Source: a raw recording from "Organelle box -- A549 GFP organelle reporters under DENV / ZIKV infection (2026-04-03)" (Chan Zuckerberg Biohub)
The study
Live A549 human lung adenocarcinoma cells, each well carrying one GFP-tagged organelle marker, were imaged in 3D every 6 h on a spinning-disk confocal in two uninfected wells, one Dengue-virus well and one Zika-virus well. The collection lets organelle appearance be compared across these conditions.

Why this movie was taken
It is one of nine Zika-well fields filmed with this marker, and was not chosen for what it shows. Left: GFP-tagged LAMP1, a lysosome marker, as the archive's maximum projection, which may not span the full cell depth. Right: label-free phase, one plane, reconstructed from brightfield. Scale 0.352 µm per pixel. There are four frames, at 0, 6, 12 and 18 h after the first; filming began an unspecified few hours after virus was added, and the dose is not given. No channel reports which cells are infected. Cells can move, divide or detach unseen between frames. GFP is reduced in size, shown at gamma 0.7 with fixed contrast, and can saturate; bleaching, drift and focus are uncorrected. Fields of one well may overlap and are not independent replicates.

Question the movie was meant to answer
Do the LAMP1-GFP signal and the cells' appearance in phase change over 18 h in a Zika-virus-exposed well, and how does this compare with the other wells?

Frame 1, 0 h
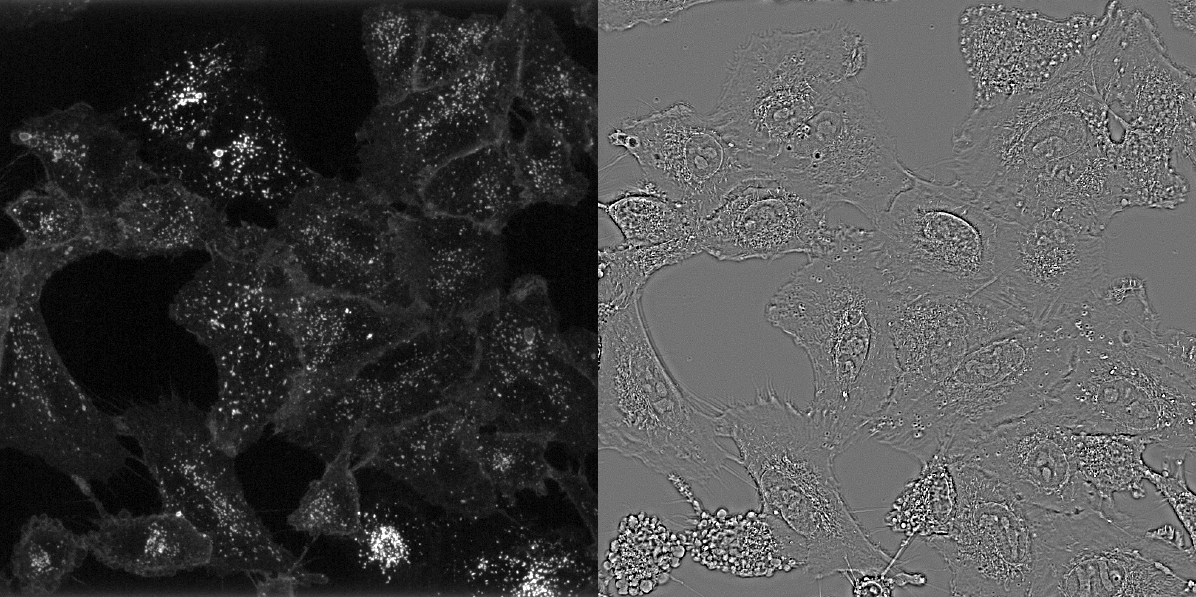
LAMP1 is a heavily glycosylated protein in the limiting membrane of late endosomes and lysosomes, the acidic compartments where A549 cells digest endocytosed and autophagic cargo. Much newly made LAMP1 travels via the plasma membrane before endocytosis (PMC13193097), and motors move lysosomes along microtubules between the nucleus and the cell edge. Zika meets this pathway early: in other work it is endocytosed and fuses in acidified late endosomes (PMC6500006), then replicates on ER membranes and can cause vacuolation and death in some cell types. The movie asks whether lysosomes and cell form change over 18 h.

Now, most cells form a spread, incomplete epithelial sheet with clear nuclei and nucleoli; about a fifth of the field is still bare. They carry many separate LAMP1 puncta around the nucleus and through the cytoplasm, with faint signal outlining cell borders, probably the surface pool. Expression or lysosomal load differs: two adjacent nuclei near the top lie among much brighter lysosomes with little surface signal. A few of these are swollen rings up to about 3.5 µm across that coincide with dark vacuoles in phase, and a compact cluster of small refractile bodies beside them carries weaker LAMP1. Two more LAMP1-rich cells lie along the bottom, one with its lysosomes tightly packed.

Two adjoining cells at the lower left are covered in blebs, and a few others have knobbly surfaces. Both of the pair keep a continuous LAMP1 outline and a compact group of discrete lysosomes, so blebbing during spreading or after division is as likely as early death. Virus was added hours before, so this is not an uninfected baseline, and neither the blebbing nor the ring-shaped lysosomes can be assigned to Zika.

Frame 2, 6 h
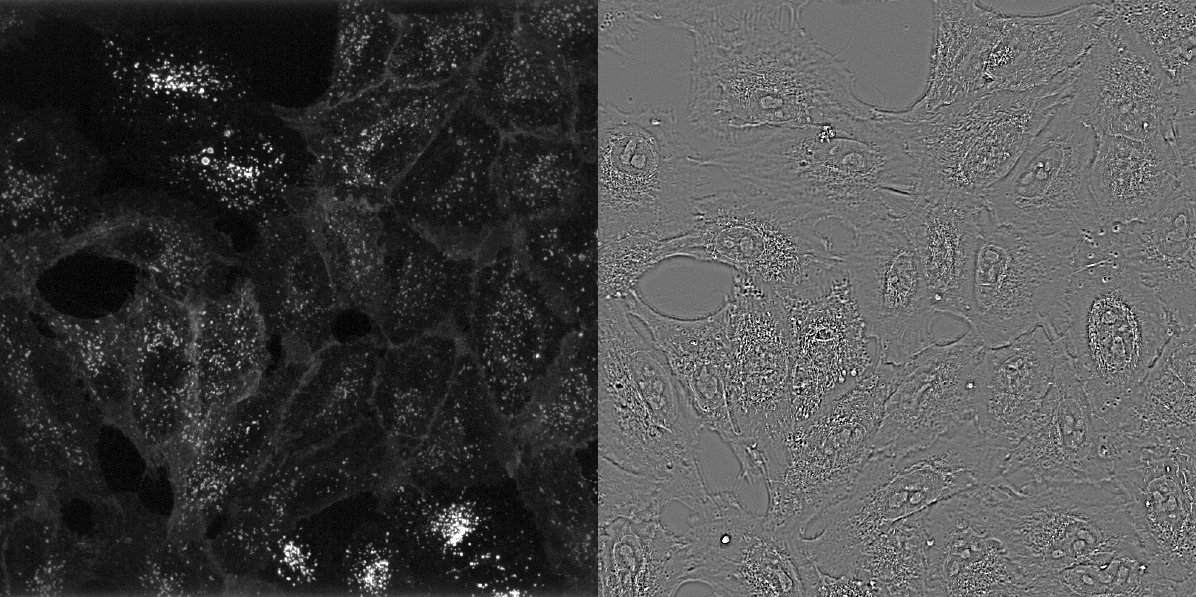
The epithelial sheet is closing its gaps rather than breaking down: bare area falls from about a fifth to 7% of the field as cells spread and crowd into the large space on the left, leaving smaller holes, and more nuclei now fill the field. Migration and division probably both contribute, though no division was caught.

The two blebbing cells at the lower left are gone and flat cells with intact nuclei occupy their place. They may have respread, perhaps as daughters finishing mitosis, moved away, or detached; six hours is too long to tell.

The two strongly LAMP1-positive cells near the top have moved apart, their nuclei now roughly 30 µm from each other, and each keeps its lysosomes gathered near its nucleus. Swollen rings persist in the lower one, again matching dark bodies in phase, and the refractile cluster with weak LAMP1 stays with it, now against its nucleus. Along the bottom, where two LAMP1-rich cells lay before, three bright clusters and part of another are in view, in cells that look well spread; they could have divided or migrated in. Puncta elsewhere are slightly dimmer, which bleaching, focus or cell spreading could explain. No widespread vacuolation or lysosomal collapse is visible, but infection status remains unknown.

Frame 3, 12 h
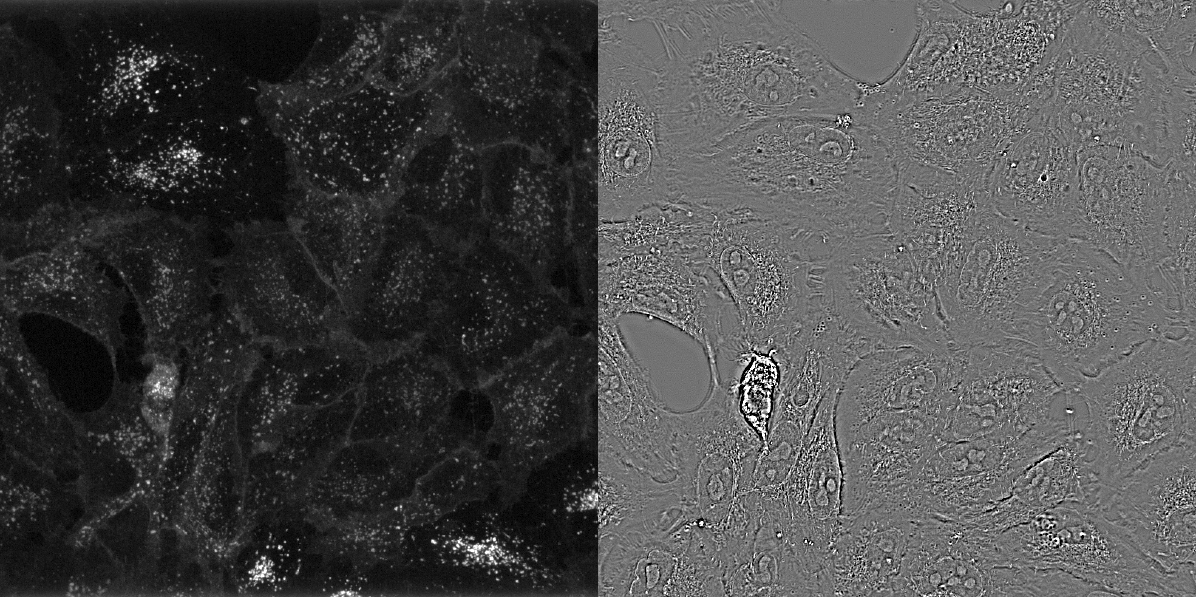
The epithelial sheet holds together while one cell in the crowded lower-left region has pulled in. It is narrow, granular and strongly refractile, with short spikes and a tapering tail that are probably retraction fibres. Its LAMP1-GFP has become a bright haze in two lobes, with concentrated puncta in the brighter one. Contraction thickens a cell and stacks its lysosomes and surface membrane in the projection, so the haze need not mean more LAMP1 or leaking lysosomes. The irregular outline suits early death or detachment better than mitotic rounding, but 6 h sampling cannot decide, and Zika cannot be assigned as the cause.

In the lower of the two LAMP1-rich cells near the top, the conspicuous swollen rings are no longer seen. Most of its lysosomes are now small puncta in two perinuclear groups, so swelling there was not progressive. Small dark bodies remain nearby in phase without matching rings, so the rings may have shrunk by fission or lost LAMP1, or they may lie outside the projection. The compact refractile cluster beside its nucleus persists with its weak LAMP1 signal, so that material has been neither dispersed nor digested. Round, vacuole-like bodies appear in phase beside the nucleus of a LAMP1-rich cell at the lower right, but most neighbours keep flat bodies, clear nuclei and scattered puncta.

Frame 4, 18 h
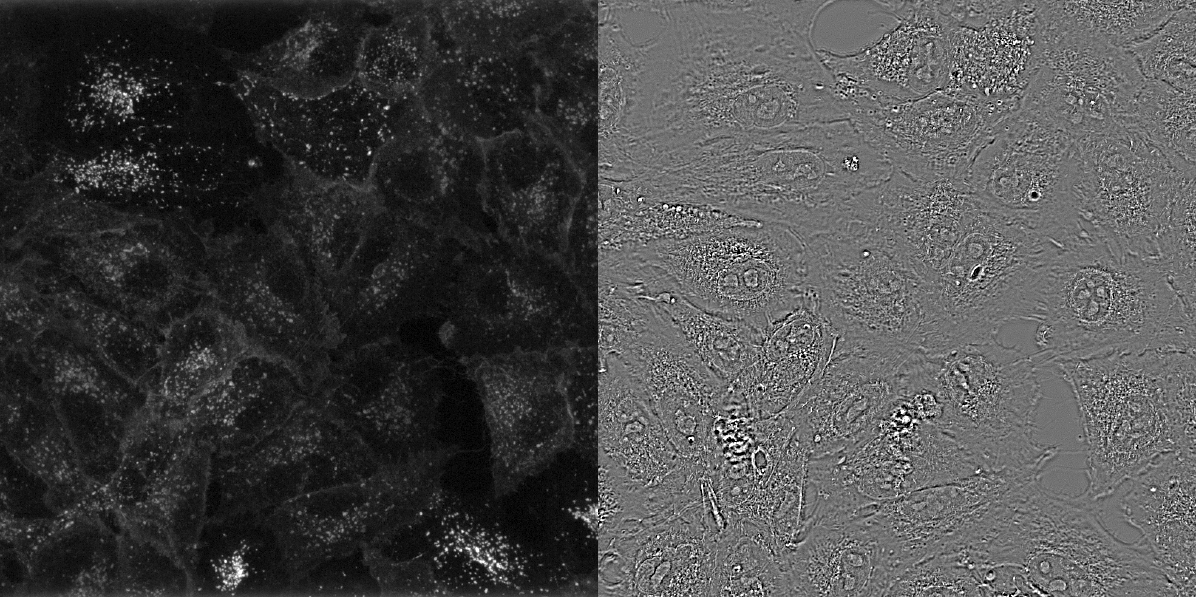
The epithelial sheet keeps rearranging without breaking down. Cells have spread across the large gap on the left and narrowed the one at the top, while the small opening at the right has widened to several hundred square micrometres beside a cell with a sharp free edge, as local pulling and migration would do.

The contracted cell is no longer recognisable. A compact cell with perinuclear lysosomes lies near its former place, and coarse refractile bodies sit just below, so it may have respread or died and left debris. A second such cluster has appeared nearer the centre. Neither has matching bright LAMP1 rings, unlike the swollen lysosomes seen earlier, so these are probably not simply swollen lysosomes; debris or other vacuoles are possible. At the lower right the group of vacuole-like bodies is no longer seen beside the LAMP1-rich cell's nucleus.

In the lower LAMP1-rich cell near the top, the two lysosome groups now form one elongated field to one side of the nucleus, still without conspicuous rings. Outlying lysosomes lie in rows along the cell's long axis, as transport on aligned microtubules would place them, and the weakly LAMP1-positive refractile cluster remains just beyond the nucleus. Most cells keep discrete, dimmer puncta. Over 18 h the marked changes are local and cannot be attributed to Zika.

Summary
A549 cells digest endocytosed and autophagic cargo in LAMP1-bearing lysosomes, which motors move along microtubules. In other work, Zika enters by endocytosis, fuses in late endosomes (PMC6500006) and then replicates on ER membranes.

At 0 h the cells form a gapped sheet with scattered LAMP1 puncta. A few cells are much brighter, some with swollen rings, and two cells at the lower left are blebbing but keep discrete lysosomes. By 6 h spreading cells have filled much of the open space, more nuclei are in view, and flat cells occupy the blebbing cells' place. At 12 h one lower-left cell has contracted around a LAMP1 haze, while conspicuous rings are gone from the lower of the two bright cells near the top. By 18 h the contracted cell is no longer recognisable, two clusters of coarse refractile bodies have appeared, and the left gap has closed while one at the right has widened. A small refractile cluster with weak LAMP1 stays with the lower bright cell throughout. Most cells stay flat, with clear nuclei and discrete lysosomes.

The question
Partly. Phase shows bare area falling from about 19% to 7% between 0 and 6 h and to 3% by 18 h, then local contraction at 12 h and refractile clusters at 18 h, without widespread rounding, vacuolation or loss. LAMP1 stays punctate in most cells; rings fade from view in one bright cell between 6 and 12 h. In ordinary cells punctum contrast drifts down by about 15% while the diffuse signal holds, with no clear shrinking of puncta.

Sampled fields from the other wells look alike. Punctum contrast also falls in two uninfected fields (about 11% and 22%), one Dengue field (15%) and two other Zika fields (23-25%), so bleaching, focus or crowding is a likelier cause than Zika. Gaps shrink in all of them to different extents. Knobbly cells, very bright LAMP1 cells and coarse refractile bodies also occur in uninfected fields. No Zika-specific change is evident, but nothing marks infected cells, the first frame follows virus addition, and these few fields cannot exclude a small effect. Little visible damage is not surprising: in other work wild-type A549 cells kept their confluency for six days after low-dose Zika (PMC7349056), though the dose here is unknown.

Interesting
1. The LAMP1-bright cells show intense lysosomes but only about a third of the diffuse and surface signal of dimmer neighbours, at 0 h and still near the top at 18 h. Similar cells occur in uninfected and Dengue wells, so this is probably variation within the cell line rather than infection. It could reflect different LAMP1 trafficking or tag expression, or another bright signal such as autofluorescence. The contrast is clear, its cause uncertain. Surface LAMP1 antibody staining, an untagged control and subcloning would test it.

2. Swollen rings, matching dark vacuoles in phase, are seen in the lower bright cell at 0 and 6 h but not later. Lysosomes or late endosomes may swell reversibly, then shrink by fission. Confidence is low because the projection may miss them and small dark bodies remain in phase at 12 h. Full z-stacks every few minutes, with dextran loading and PIKfyve inhibition as a swelling control, would help.

3. The 18 h refractile clusters lack matching bright LAMP1 rings, whereas the small cluster kept by the lower bright cell carries LAMP1 in every frame, as a long-lived lysosomal or engulfed residue might. The new clusters could be debris from dead cells, engulfed fragments or non-lysosomal vacuoles; coarse refractile bodies also form in uninfected cells, so they are not a sign of Zika by themselves. Their appearance is certain, their identity is not. Membrane dye, annexin V, an ER marker and viral-antigen staining would separate these, with counts in every well.

